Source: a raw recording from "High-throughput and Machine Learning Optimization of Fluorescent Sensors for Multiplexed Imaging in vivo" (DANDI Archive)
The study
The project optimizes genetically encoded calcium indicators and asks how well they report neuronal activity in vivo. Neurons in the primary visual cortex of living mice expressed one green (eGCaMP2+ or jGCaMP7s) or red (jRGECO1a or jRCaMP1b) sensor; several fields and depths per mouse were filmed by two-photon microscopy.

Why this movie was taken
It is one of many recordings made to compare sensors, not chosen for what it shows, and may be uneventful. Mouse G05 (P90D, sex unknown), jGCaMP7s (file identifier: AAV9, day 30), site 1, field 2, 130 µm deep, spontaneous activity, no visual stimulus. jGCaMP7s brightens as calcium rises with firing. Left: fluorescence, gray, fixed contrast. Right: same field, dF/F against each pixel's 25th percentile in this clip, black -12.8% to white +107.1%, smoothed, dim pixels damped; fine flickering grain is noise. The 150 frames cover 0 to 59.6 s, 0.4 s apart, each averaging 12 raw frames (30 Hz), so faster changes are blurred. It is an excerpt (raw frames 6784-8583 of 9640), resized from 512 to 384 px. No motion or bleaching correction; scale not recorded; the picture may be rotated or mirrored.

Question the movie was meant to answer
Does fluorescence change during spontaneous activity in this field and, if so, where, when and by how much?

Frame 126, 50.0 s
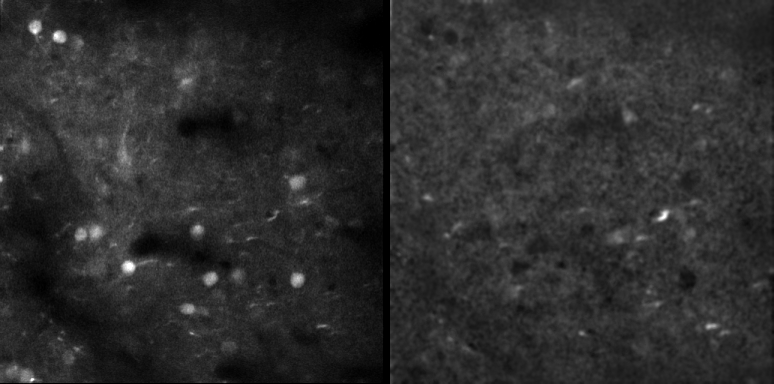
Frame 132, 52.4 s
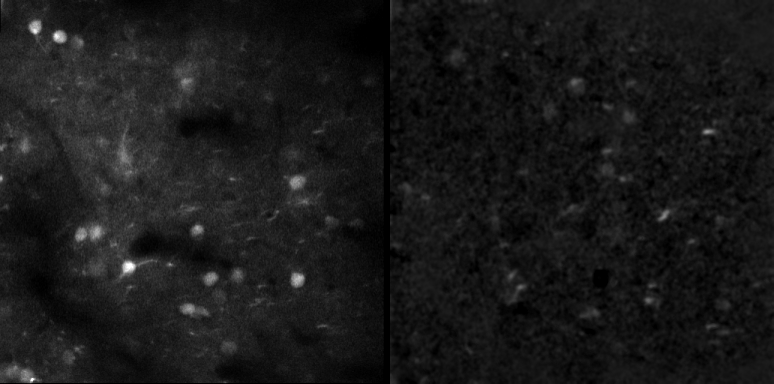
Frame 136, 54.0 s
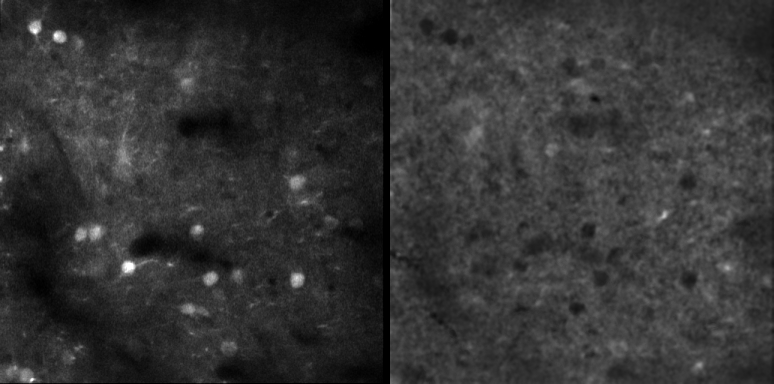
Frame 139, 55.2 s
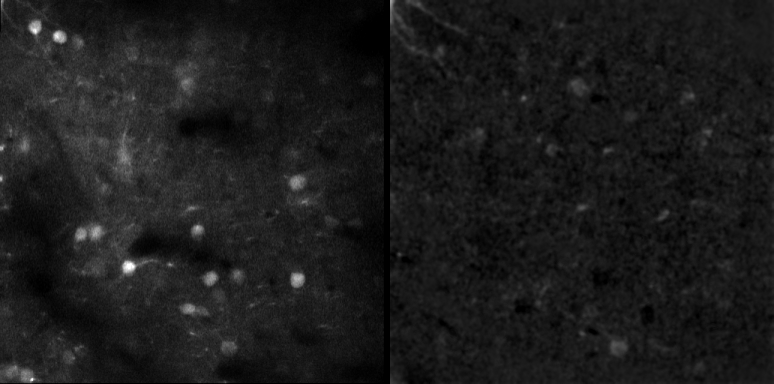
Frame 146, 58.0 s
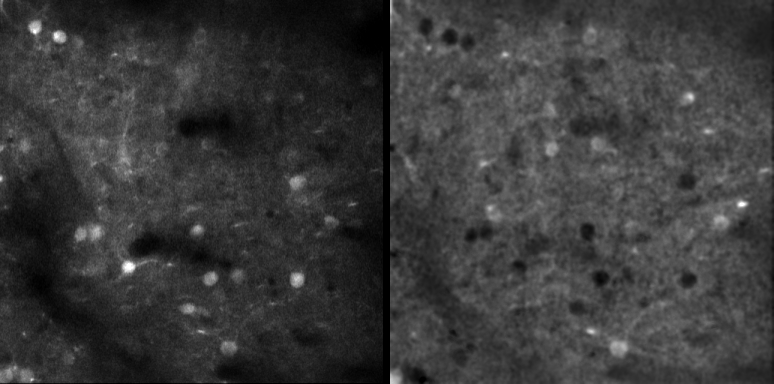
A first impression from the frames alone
Cells active in the first seconds become active again together at the end of the minute. Seen: the soma above the upper vessel, the soma beneath it, the cell to the side, the lower-tissue soma and the elongated lower cell are all raised in roughly the first 2-7 s. They appear to return at the same positions, more weakly and staggered: above the vessel about 50-55 s, elongated cell about 52 s, side cell 54-55 s, lower soma 54-60 s, beneath the vessel 57-60 s. Most are weak or absent in the middle of the clip, though the soma beneath the vessel also rises weakly near 13.6 and 33.6 s. The notes treat most of these late events as separate recruits. Established: spontaneous cortical activity can reuse groups of co-active cells. Inference: this may be a loose ensemble reactivating. A slow return of the focal plane to its starting depth could also bring the same cells back into view, and the choice of cells was made after looking.

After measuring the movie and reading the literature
Early-active cells brighten again, but not together
Five of five chosen mouse visual-cortex cells that were bright at the start of the minute did brighten again near its end, but one by one over about eight seconds, and a coordinated return is not shown: timing tests found none, while one test on a chosen subset of cells hinted at a weak one.

The late brightenings are real in five of five cells: peaks of 0.24-0.46 dF/F against noise of 0.02-0.04, and they persist whatever weight is given to the surrounding tissue. Lateral motion is at most 0.2 px. One cell, above the vessel, returns as a crescent beside a blurred neighbour and is less certain.

'Together' is not supported. First clear late onsets spread from 49.2 to 57.6 s. Three of five cells also reach 0.33-0.41 at about 16 s, during a field-wide rise, though those values depend on the neuropil weight.

The decisive tests, the full 9640-frame recording and a z-stack, could not be run. The tests that could be run disagree. Against coordination, sliding each cell's onsets in time gives as many cells per window as seen (five in 10 s against 4.15, p = 0.22). The last 10 s do not resemble the first 5 s across 144 regions (rho 0.09, p = 0.12). Of 16 early-active regions 9 rise in the last 13 s, against 8.32 expected from their own shifted traces (p = 0.45).

For it, five-cell correlation over 7-60 s is 0.16 (p = 0.036). After dropping regions that follow the slow trend of bright cells, 86 regions give rho 0.28 (p = 0.003, or 0.028 across windows), falling to 0.20 (0.18 across windows) without the five; a second region set did not repeat it (0.09, p = 0.19). Early-active regions exceed the others only in the later part (9/16 v 15/74 at the end, p = 0.01; 7/16 v 29/74 at 12-25 s), mainly because the others go quiet. They were not clearly more active beforehand (p = 0.17), so I do not claim that.

A return of the focal plane is unlikely: bright cells drift away from their starting level and four of five cells run opposite to them. Stable texture does not return to its opening state, but a blur control shows that this measure misses small changes.

None of five other movies shows a clear late return; 572 hints at one in a subset.

What is seen is a staggered set of transients in five chosen cells; cause and coordination are untested beyond this minute. My best reading, about 70%, is mostly independent spontaneous activity plus field-wide events; a weak ensemble remains possible at about 20%. Recurring spontaneous ensembles in this area are known (PMC8376248), so nothing new is left. Averaging over 0.4 s cannot create the stagger; choosing one minute that starts with bright cells favours the story.

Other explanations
1. Weak loose ensemble (reader's inference), about 20%. For: items a, b, c and e. Against: staggered by 8.4 s; no excess in any onset test or in the early-active ROIs' own rate; b fails in the second ROI set; the group is post hoc. Cannot be excluded from one minute.
2. Focus returning to the starting depth, about 7%. For: bright labelled cells fade late (five-cell mean +0.07 at the start, -0.07 at the end), so some drift or a falling resting signal is possible. Against: that trend moves away from the start; A-D run opposite to it in the last 20 s (-0.25 to -0.53; the ROI used there for E was its round neighbour, +0.48, which follows the trend); stable texture does not return towards the first 4 s (0.950 last, 0.956 mid). Control: synthetic blur of 1.5 px lowers the measure to 0.939, but 0.5-1 px leaves 0.952-0.956, so it is blind to small blur, and blur is not an axial shift.
3. Neuropil or field-wide flashes leaking in, about 3%. B, D and A (second step) coincide with the 58 s rise; but late peaks survive all annulus weights. The 16 s peaks depend more on the weight (A 0.37-0.71, C -0.01 to 0.38), so those are less certain.
4. Lateral motion: excluded above 0.2 px.

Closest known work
PMC8376248 (opened, passages), nearest: spontaneous ensembles in mouse visual cortex layer 2/3 recur beyond shuffled controls, some for up to 46 days. Same: region, method, kind of phenomenon. Different: 5 min sessions, GCaMP6s/6f, defined ensembles. Nothing is left as new here: a staggered return is not established, and a proven one would be a known kind.
PMC7318612 (opened, passages): focal-plane shifts change brightness of small boutons in two-photon imaging; relevant to rival 2, but it used a reference volume that is lacking here.
PMC10441480 (opened, keyword passages): origin of eGCaMP2+.
PMC4338011 (abstract only): anaesthesia raises spontaneous pair correlations in V1; animal state not recorded here.

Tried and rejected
First late similarity of rho 0.28, p = 0.0006: not trusted; shared baseline, parametric p. My earlier statement that the early-active cells are simply more active was too strong and is withdrawn: the whole-clip rate is 2.56 v 1.53, but before 46 s only 1.69 v 1.31, p 0.17. Minus-five and trend tests dropped the ROI at (188,308) for E, its round neighbour about 10 px away, because detection merged them. A check failed on syntax; rerun as a check. The 'p max 0' values in 572, 575 and 571 come from the 10 s window, i.e. decay from the start.
Processing: averaging 12 raw frames blurs timing by 0.4 s and cannot make or hide an 8 s stagger. The 25th-percentile baseline affects dF/F size and the display, not the onset times. The one-minute excerpt, beginning with cells already bright, invites a 'start and end' story and is the main limit.

